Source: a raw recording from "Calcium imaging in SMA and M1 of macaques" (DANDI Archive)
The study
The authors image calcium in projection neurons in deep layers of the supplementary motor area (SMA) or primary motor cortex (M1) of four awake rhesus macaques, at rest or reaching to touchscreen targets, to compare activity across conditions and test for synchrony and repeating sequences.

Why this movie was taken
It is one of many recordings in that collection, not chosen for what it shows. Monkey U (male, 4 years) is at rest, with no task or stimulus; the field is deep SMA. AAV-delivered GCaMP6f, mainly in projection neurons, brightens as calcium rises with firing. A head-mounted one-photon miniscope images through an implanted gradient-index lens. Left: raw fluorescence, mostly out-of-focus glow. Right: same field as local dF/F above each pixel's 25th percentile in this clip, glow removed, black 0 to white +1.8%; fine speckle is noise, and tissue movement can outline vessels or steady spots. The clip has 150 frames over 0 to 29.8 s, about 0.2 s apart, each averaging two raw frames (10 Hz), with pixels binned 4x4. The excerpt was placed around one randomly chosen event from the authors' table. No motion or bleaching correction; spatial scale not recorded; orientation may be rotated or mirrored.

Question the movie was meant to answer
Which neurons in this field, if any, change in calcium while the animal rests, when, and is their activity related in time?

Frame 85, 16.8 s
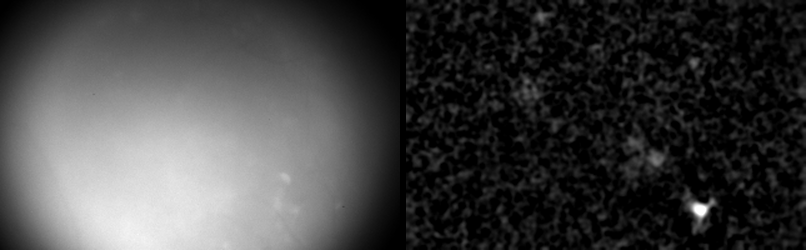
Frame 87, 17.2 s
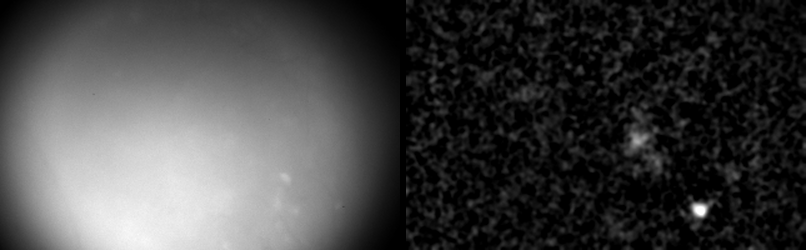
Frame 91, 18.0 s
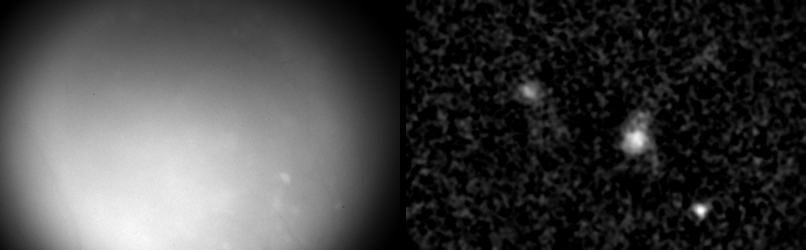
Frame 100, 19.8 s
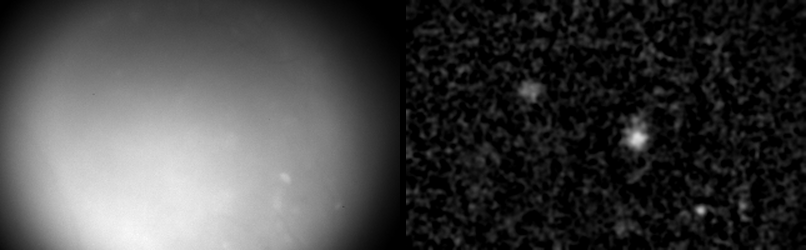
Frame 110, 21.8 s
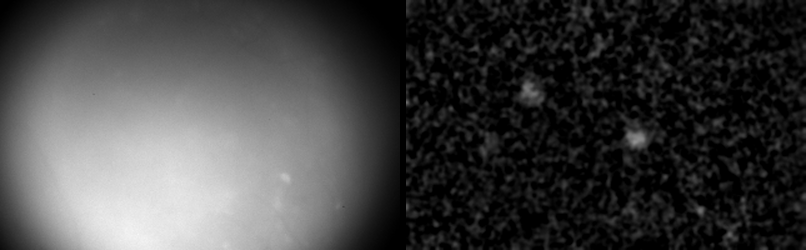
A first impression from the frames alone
The same processes fill with calcium in two bursts and clear well before the soma. Short arms leave the soma in about the same directions in both bursts (16.8 to 17.0 s and 26.2 to 27.2 s) and fade within about a second, while the soma stays bright for several seconds. At 26.0 s a hook-like process beside the soma is already visible before the other arms are strong, so the arms may not be recruited in the same order each time. Repeated geometry argues for dendrites carrying burst-evoked calcium. Dendritic signals are not expected to be easy to resolve with a one-photon miniscope through a lens in deep macaque cortex. If real, soma and proximal dendrite could be compared burst by burst in an awake primate. A vessel edge or motion could still contribute to single arms.

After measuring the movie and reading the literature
Nerve cell's branches light up in each burst
In a resting monkey's motor cortex, one nerve cell showed branch-like arms in the same directions in both of its two recorded activity bursts, but whether the arms dim sooner than the cell body could not be settled.

Deep projection neurons in motor cortex have thick dendrites that should take in calcium when the cell bursts. The first reader claimed that arms of one neuron repeat, clear well before the soma, and are perhaps recruited in varying order. What failed or could not be tested comes first.

Early clearing is not established. Against the expectation that arms follow the soma, only 2 of 6 registered arm-bursts and 1 of 6 regressed ones fall below z -2, and one goes strongly the other way. The three-arm mean falls early in burst 1 (z -4.4) but not burst 2 (z 0); regression removes the effect (z +0.7). Fits favour the arms somewhat (1.5-1.8 s against 2.1-2.7 s). Arms are 6-8% of the soma signal, so they sink below display noise while the soma is clipped; the eye overstates the difference. Variable recruitment order is not supported: the frame-131 hook overlies another cell's process lit since about frame 124. Averaging many bursts in the full session, and anatomical confirmation, could not be done.

What remains is the repeated geometry: 1 cell, 2 of 2 bursts. Arms chosen separately lie within 4 degrees of each other (36/32, 131/131, 254/256), and profiles match at 0.82-0.83 within 10-24 px after regression. Without regression the 14-24 px match was 0.58, below its best rotated control, in one version and 0.65, just above it, in another. The lower arm is weak in burst 2 without regression. Outside bursts the three-arm mean stayed within 0.06%, against 0.21-0.29% in bursts.

Could processing have made it? The display filter did not, since the arms are in the raw panel. Pixel binning and frame pairing blur arms rather than create them (inference). Burst averaging could mix arms of different cells, but single frames show them too. The excerpt limits the count to two bursts. One-photon light is a projection, so an out-of-focus process of another cell could overlap, as the hook shows.

Across the six movies, 3 of 11 testable peaks pass the geometry test. The two others are an elongated soma and a cell in a moving field, so passing is not by itself proof of dendrites.

Seen: anchored arms repeating in two bursts. Inferred: proximal dendrites of this cell. Untested: back-propagating spikes as cause. Nearest known work is mouse layer 5 two-photon imaging showing slower somatic kinetics (PMC6974354); macaque motor dendrites were imaged superficially with two photons (PMC8211867). The source paper, as read, only rejects dendritic segments. The finding is an ordinary biological one, of mainly practical interest.

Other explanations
1) Motion or vessel edges (about 10%). For: steady spots and lines lie nearby; the geometry test also passes a cell in a moving movie, so repeat geometry alone does not prove dendrites. Against: shifts under 0.05 px at the peaks, survival of registration and regression, absence outside bursts.
2) Processes of other cells. Likely for the frame-131 hook (about 75%). Unlikely for the arms, which rise with this soma in both bursts.
3) Filter or optical point-spread artefact (under 5%). The raw panel shows the arms; the double spot at (121,218) lacks them by eye.
4) Same decay, arms only fall below visibility first (about 55%). For: 4 of 6 registered and 5 of 6 regressed arm-bursts are not below z -2; regressed mean z +0.7. Against: burst 1 mean z -4.4 and upper-right arm -1.7/-2.1, fits in a check.
5) Indicator saturation prolonging the soma: not testable here.

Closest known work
Nearest: PMC6974354 (opened, passages), mouse V1 layer 5, two-photon GCaMP6s: slower rise and decay in soma than dendrites, coupled events. Same biology; species, area and optics differ. Left as new: only that arms of a deep macaque neuron can be seen in two bursts with a one-photon miniscope.
PMC12192352 (opened in part): same data, dendritic segments only as rejects.
PMC6664352 (opened, passages): review; somatic decay about 150% of proximal apical dendrite.
PMC8211867 (opened, passages): macaque motor cortex dendritic calcium, two-photon, superficial apical dendrites.
PMC5504123 (opened, passages): rat slice layer 5 basal dendrites, calcium from back-propagating spikes.
PMC8382832 (opened, passages): one-photon GRIN imaging in macaque V1; keyword search found no dendrite passage.
PMC9588025 (opened, passages): two-photon GRIN imaging in monkey and rabbit; spines hard to resolve.
PMC8329299 (opened, passages): commentary on macaque two-photon dendrite and one-photon miniscope imaging; the miniscope paper (Bollimunta et al.) was not found.
PMC5953536 (opened, no match for dendrites).

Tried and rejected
Coarse angular bins and percentile masks understated the match. The first 'same kinetics' test (z -3.45, -2.57) was dropped because later versions disagree. Both gamma directions tried, same conclusion. Single-frame arm sd 0.12-0.14% is too noisy to order onsets. Bottom-edge cell: process tau 0.84 s against 2.77 s for a soma cut by the frame edge, but the mask was chosen on the same event, so only a lead. The upper-right arm was singled out after seeing the data, and its burst 1 result reverses with regression. Not possible here: averaging all bursts in the full session, native resolution, two-photon or sparse labelling.

